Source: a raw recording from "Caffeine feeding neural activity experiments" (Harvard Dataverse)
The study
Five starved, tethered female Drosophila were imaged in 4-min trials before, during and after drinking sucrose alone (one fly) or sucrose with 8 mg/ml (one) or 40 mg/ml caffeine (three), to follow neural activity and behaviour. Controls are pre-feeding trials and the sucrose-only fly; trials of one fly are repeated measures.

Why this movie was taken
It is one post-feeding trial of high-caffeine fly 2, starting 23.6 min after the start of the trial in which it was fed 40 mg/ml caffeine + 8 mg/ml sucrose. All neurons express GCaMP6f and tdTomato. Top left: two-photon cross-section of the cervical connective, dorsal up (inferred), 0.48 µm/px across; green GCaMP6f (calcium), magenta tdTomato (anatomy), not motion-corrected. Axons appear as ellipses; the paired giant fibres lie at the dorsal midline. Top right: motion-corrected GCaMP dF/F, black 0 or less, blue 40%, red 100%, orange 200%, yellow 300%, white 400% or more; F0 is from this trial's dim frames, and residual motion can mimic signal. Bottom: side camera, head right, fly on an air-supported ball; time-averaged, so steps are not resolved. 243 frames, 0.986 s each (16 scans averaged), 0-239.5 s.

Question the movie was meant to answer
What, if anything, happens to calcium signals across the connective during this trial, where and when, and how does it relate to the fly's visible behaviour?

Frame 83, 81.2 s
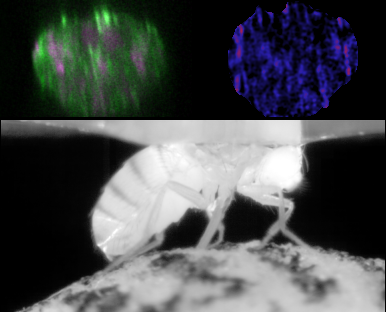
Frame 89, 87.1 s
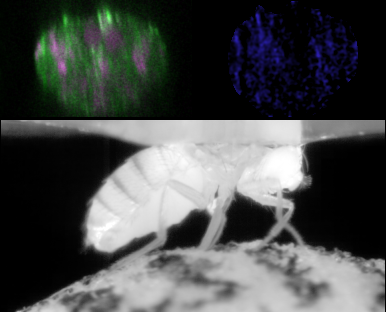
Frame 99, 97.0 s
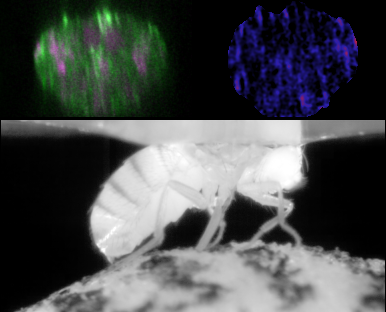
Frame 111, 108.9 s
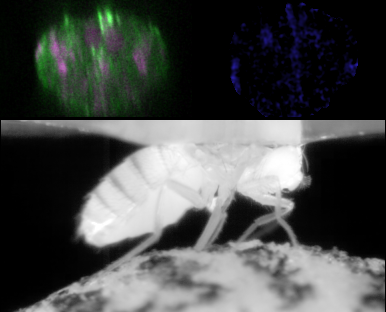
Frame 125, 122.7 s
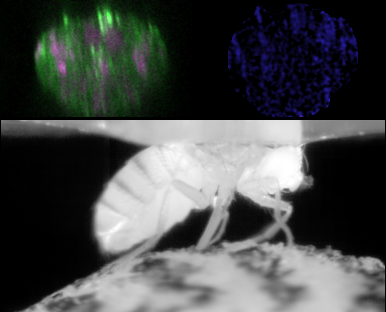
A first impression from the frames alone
A repeated two-stage cycle: diffuse rise at withdrawal, then selective dorsolateral firing seconds later. After withdrawals at 81, 97, 127, 150, 178, 208 and 237 s, paired dorsolateral activity follows at 85, 102-107, 137, 152-155, 181-185, 212-220 and 239.5 s, usually as the mouthparts re-emerge or the abdomen lifts. This order suggests one motor program with two axon populations active in sequence, and would explain why lifting alone predicts dorsolateral firing poorly: the relevant event may be the lift or re-extension that follows a withdrawal. The delay varies from about 2 to 11 s, and dorsolateral bursts at 67.3 and 232 s have no close preceding withdrawal.

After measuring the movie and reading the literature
Mouthpart retraction precedes delayed dorsolateral nerve-bundle bursts
In one fly about 24 minutes after a high caffeine dose, six of nine mouthpart withdrawals with enough recording after them were followed 4-11 seconds later by strong activity in paired dorsolateral bundles of the neck nerve; the three early ones were not, and no such link was seen in four recordings from other flies.

This fly had taken the high caffeine dose about 24 minutes earlier and moved its ball little. Every so often it pulled its mouthparts in, usually with the abdomen already low (8 of 10 times, against 37% of frames). A brightness detector found ten withdrawals, including all seven the first reader listed.

The sequence holds for part of the trial only. Nine withdrawals have enough recording after them. The first three had no clear dorsolateral burst; all six later ones did, peaking 4-11 frames afterwards. In the tenth, at 236.5 s, the bundles were already active at withdrawal and the recording ends. Five of thirteen bursts had no withdrawal in the preceding window, and none of four movies from other flies showed the link, though walking and grooming weaken that test.

At withdrawal, calcium rose briefly through the connective, including midline and ventral parts. The nerve also jumped sideways, and the brightest rim spots are partly movement. Inside the nerve, however, green rose in nine of ten events while the red anatomical dye changed little, and a midline residual survived correction for red signal and shifts. Stage one therefore probably contains real calcium signal.

Stage two has another map: paired bundles beside the midline brighten while the midline does not. They were unusually quiet before withdrawals and most active 5-6 frames after. A scan of all lag windows, corrected for the search, gives p 0.029 for all withdrawals and 0.004 after 60 s. The result leans on large late events: without the one at 207.8 s, the raw-amplitude test gives p 0.20, the rank test 0.037. Time since withdrawal predicted held-out activity better than posture, though modestly (R2 0.257 against 0.12-0.13). Lifts that followed a withdrawal carried bursts in six of seven cases.

A single motor program is not shown. Withdrawals recur near 29 s late on and bursts grow with time, so two slow processes could have drifted into phase; surrogates that keep slow rhythms were not run, and no second trial of this fly was available. Cause, caffeine dependence and axon identity are untested. One-second averaging blurs onsets but cannot create delays of several seconds.

The source paper describes later caffeine waves, after 29 minutes, in a different regional order. Ascending neurons that integrate proboscis extensions over more than ten seconds are the nearest cellular precedent. What remains new is a withdrawal-linked two-stage pattern in one fly, not found in the passages read or in the searches.

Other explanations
(a) Two separate slow processes drifting into phase, about 30%. For: late withdrawals recur near 29 s (22.8, 28.7, 29.7, 28.7 s), DL activity grows with time, 3 of 3 early withdrawals fail, lag varies 4-11 frames, DL autocorrelation peaks at 34.6 s, not 29. Against: max-stat p 0.029 and 0.004; only 6 informative cycles.
(b) Residual motion: about 15% for most of stage 1, under 5% for stage 2. For: image jumps, rim spots, DL red rise up to 9%. Against: green residuals after red and shift regression in 9 of 10; bilateral DL green rise of up to 76%.
(c) Early form of the published late caffeine waves, about 25%, compatible with the best explanation. For: dose, 23.6-27.6 min, growing amplitude, stillness. Against: published order is dorsomedial, dorsolateral, ventral, giant fibres last; here ventral and midline come first, and giant-fibre-region green at DL peaks is -5 to +6%. Unfed and later trials of this fly were not available.
(d) Lifting or extension alone drives DL, about 10%. For: DL is higher when lifted (0.246 vs 0.173 after withdrawal; 0.104 vs 0.071 otherwise). Against: alignment to lift, lowering, extension gives max-stat p 0.115, 0.107, 0.35; DL > 0.2 in 7% of lift-only frames vs 38% of post-withdrawal frames without lift.

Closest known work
Nearest, passages read: PMC9411199 (Hermans 2022). Same preparation and dose; ordered waves across connective regions. Differs: after 29 min, larger, different order, no mouthpart coupling in what I read.
PMC10076225 (Chen 2023, passages read): ascending PE-ANs ramp during trains of proboscis extensions and integrate over more than 10 s. Same: mouthpart events reflected seconds-long in neck axons. Differs: extension not withdrawal, sparse lines, no two-stage spatial sequence.
Left as new: withdrawal-locked nerve-wide rise followed by dorsolateral bursts (6 of 9 in one fly).
Abstracts only: PMC6395010, PMC10168698, PMC10495430 (brain-wide activity rises with walking or running); PMC2944847 (mosquito abdominal contractions), an untested lead.

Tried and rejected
Pure image motion for both stages. Alignment to lift, lowering or extension as better predictors. Ball or leg motion (R2 0.098, below trend alone). A strict clock: interval CV 0.22, autocorrelation 0.2-0.35. A whole-trial rule: early three fail. Repeat in four other movies: none, detector weakened by legs. Duplicate frames: none, smallest frame difference 2.4 grey levels. Display averaging: 0.986 s bins and smoothing can blur onsets and make stage 1 look simultaneous across regions, and cannot resolve steps, but cannot by themselves create a 4-11 s delay; black clipping of negative dF/F and a within-trial F0 affect amplitudes, though the raw green panel shows the same rises. I used all 243 frames, not an excerpt, but the recording ends 3 s after the last withdrawal.

